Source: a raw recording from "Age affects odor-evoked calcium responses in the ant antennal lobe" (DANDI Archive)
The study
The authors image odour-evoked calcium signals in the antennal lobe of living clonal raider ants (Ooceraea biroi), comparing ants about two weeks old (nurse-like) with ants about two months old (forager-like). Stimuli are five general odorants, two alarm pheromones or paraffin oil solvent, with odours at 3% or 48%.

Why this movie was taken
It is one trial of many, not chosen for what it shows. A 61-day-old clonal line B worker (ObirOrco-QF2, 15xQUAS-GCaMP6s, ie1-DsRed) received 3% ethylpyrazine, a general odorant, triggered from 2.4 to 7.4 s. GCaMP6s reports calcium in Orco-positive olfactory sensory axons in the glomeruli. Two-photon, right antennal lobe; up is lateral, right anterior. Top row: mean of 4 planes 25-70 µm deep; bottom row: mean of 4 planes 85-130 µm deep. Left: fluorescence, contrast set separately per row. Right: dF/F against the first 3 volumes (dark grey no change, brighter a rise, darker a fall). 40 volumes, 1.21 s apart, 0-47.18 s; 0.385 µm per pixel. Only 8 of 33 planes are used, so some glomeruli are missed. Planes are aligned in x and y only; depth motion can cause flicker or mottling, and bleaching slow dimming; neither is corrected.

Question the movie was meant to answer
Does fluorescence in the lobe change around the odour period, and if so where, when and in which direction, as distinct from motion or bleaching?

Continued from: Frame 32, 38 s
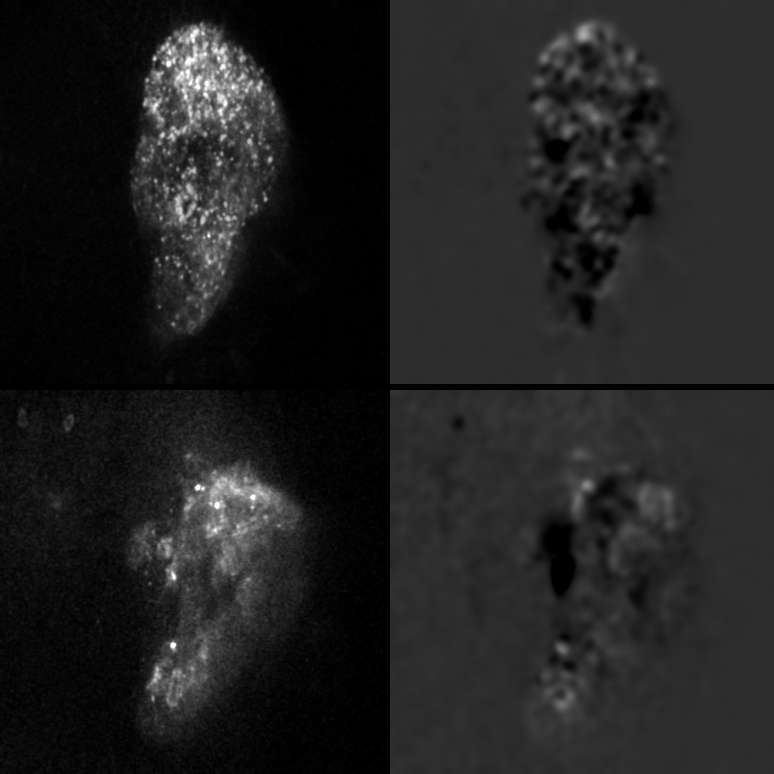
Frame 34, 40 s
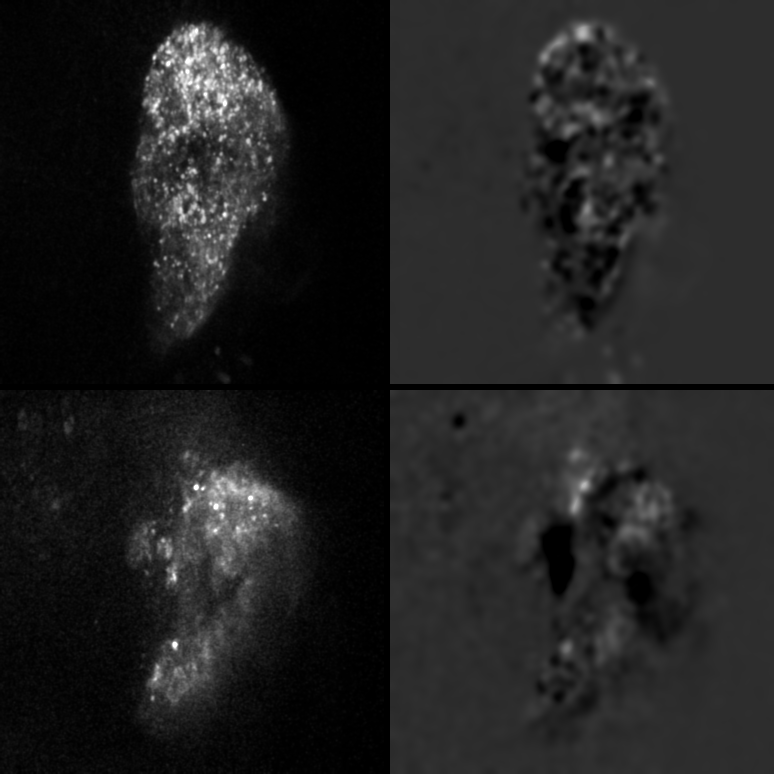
The lobe has slid back towards its displaced position over about two volumes, and the sensory terminals still show no ethylpyrazine-linked calcium rise 32 s after the trigger closed. The deep anterior flank darkened stepwise, with the rounded body becoming a compact dark spot, while the medial territory's medial end turned from bright puncta to dark ones and its lateral side gained. The beaded strand brightened and small structures reappeared beyond the shallow medial tip, as at 19 s. Opposite changes at several edges at once suit tissue tilting through the sampled depths better than inhibition of particular axons.

The lateral-anterior patch persists but is more granular. The fainter rounded gain beside it did not simply weaken with the flank: its lateral rim brightened while its anterior-medial side dimmed, leaving a crescent. That split probably reflects displacement across a glomerulus-like boundary. The posterior cluster's loss and the compact shallow spot are essentially unchanged.

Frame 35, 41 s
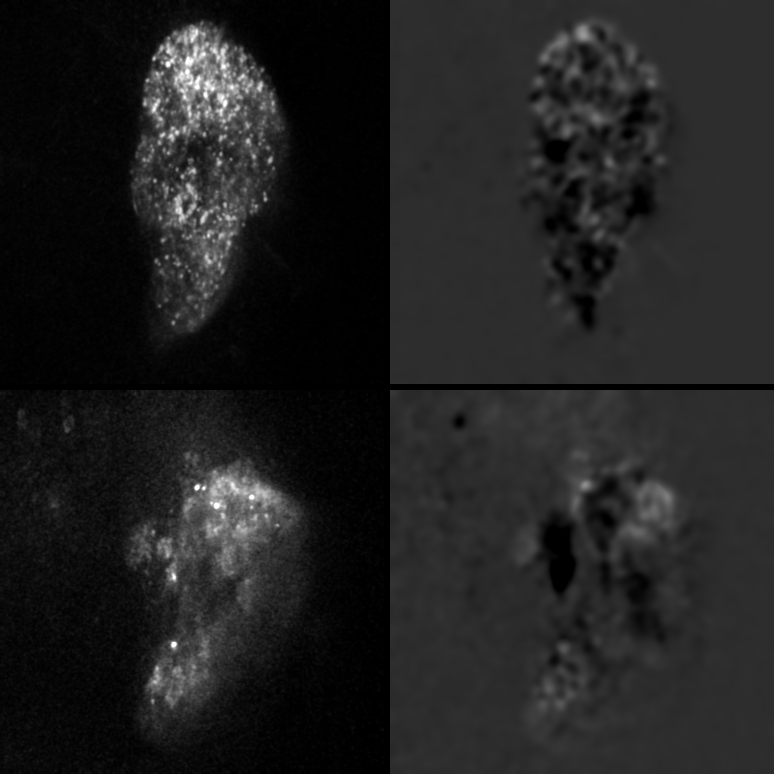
The deep lobe has partly swung back from its displaced position within one volume, and about 34 s after the trigger closed the sensory terminals still show no ethylpyrazine-linked calcium rise. The compact dark spot at the rounded body has softened into a diffuse loss, the beaded strand has dimmed, and the medial territory's dark puncta have turned bright while the gain on its lateral side has gone. The small structures beyond the shallow medial tip have also left the sampled planes.

The lateral-anterior patch has become smoother and ring-like as the flank eased, as it did at 18 s. This may be the shell of one glomerulus, but the repeated link with tissue position favours a change of depth over late calcium entry. The lateral territory's interior, just posterior to it, was already dark and has hardly changed, so it does not simply mirror this gain.

The posterior cluster's loss persists beside a brighter posterior rim, again suggesting displacement; the compact shallow spot is unchanged.

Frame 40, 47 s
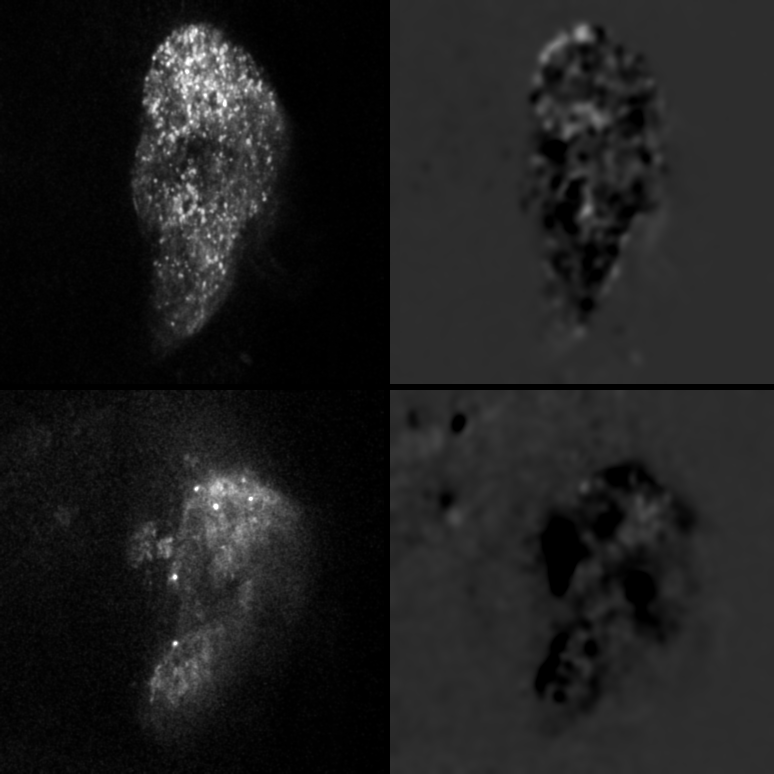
The deep lobe made its largest displacement in the final volume, and about 40 s after the trigger closed the sensory terminals still show no ethylpyrazine-linked calcium rise. Until 46 s it only swung: the anterior flank was dark at 42-44 s, then eased. Within one volume the deep mean then fell from about 2% to 19% below baseline. The lateral rim, anterior flank and medial territory darkened, the posterior cluster's loss widened and the beaded strand's gain vanished.

Small ring-shaped bodies outside the lobe, possibly cells, disappeared too, and a nearby structure left a dark-bright pair. Neither bleaching nor inhibition of sensory axons would move structures beyond the neuropil, so a depth jump is much likelier. The lateral-anterior patch, steady until 46 s, became weak and granular, which favours a depth offset over late calcium activity.

The shallow neuropil changed less. The gain at its lateral pole and posterior-lateral rim peaked at 46 s, then partly fell with the jump. Across the trial, these planes reveal no convincing odour response in either direction. The rim crescent from 4 to 15 s and the compact spot's loss began early in the odour, but one traced the lobe's outline and the other never recovered; weak responses, or responses in unsampled glomeruli, remain possible.

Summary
Orco-positive sensory neurons in the antenna send axons to the antennal lobe. In insects generally, axons sharing a receptor converge on one glomerulus; odour-driven spikes admit calcium at their terminals, which GCaMP6s reports with a fast rise and slower decay.

At 0 s, resting terminals outlined a dense shallow neuropil, deeper lateral and medial territories and a separate posterior cluster. During ethylpyrazine (2.4-7.4 s), no rounded glomerulus held a calcium rise. The lobe shifted at 4 s, largely returned at 5 s with a brief deep gain of about 6%, and shifted again at 6 s: the shallow medial tip and deep anterior flank darkened while other margins brightened and outside fibres appeared. Similar swings continued long after the odour. Slower changes overlie them: a shallow rim gain from 4 to 15 s, losses in a compact shallow spot from 4 s and the posterior cluster from 6 s, a growing shallow gradient (lateral pole up, medial third down about 10%), and a late lateral-anterior gain. The final volume brought the largest deep displacement.

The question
The movie answers partly. Fluorescence changes around the odour, in both directions, but none is convincingly odour-evoked. The 5 s gain resembles brightening already present at 2.4 s and was gone by 6 s. The rim crescent is best timed, but it hugs the lobe's outline and faded from 16 s as structures outside the lobe left view. For comparison, another ant given 48% ethanol showed two rounded spots, each about 11 µm across, that peaked near 10 s and faded over roughly 10-15 s; nothing like them appears here. Flank losses reverse within a volume and recur without odour, favouring depth motion. By 46 s each depth had dimmed only about 2%, so bleaching cannot explain the local losses of nearly 40%. The lateral-anterior gain is strongest at 40-46 s and weakens in the 47 s jump. Weak responses, slow suppression and responses in unsampled glomeruli cannot be excluded.

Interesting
1. Two bright structures dimmed steadily, largely independently of the rapid swings. The shallow spot, about 10 µm across, lost about 13% by 4 s and levelled near 40% from 17 s; the posterior cluster declined from 6 s to nearly 40% by 46 s. Odour suppression is possible, but neither recovered, and parts of the posterior cluster also dimmed by about 30% in this ant's 3% ethanol trial. Slow displacement is likelier (moderate confidence). Realigning all 33 planes in three dimensions, against a calcium-insensitive marker in the same axons and solvent trials, would separate these.

2. The lateral-anterior territory gained a compact, sometimes ring-like patch late in the trial. It could mark spontaneous calcium entry in a glomerular shell, but I favour a new depth of the same neuropil (low to moderate confidence). Odour-free recordings with depth correction would test whether it recurs.

3. The lobe moved repeatedly, and its shallow and deep parts sometimes moved independently, notably at 16-17 and 21-25 s. Movement is fairly certain; tilting or deformation is probable, and a muscle or gut source is a guess. Faster volumes with simultaneous muscle or gut recording, with and without odour, would identify the source.

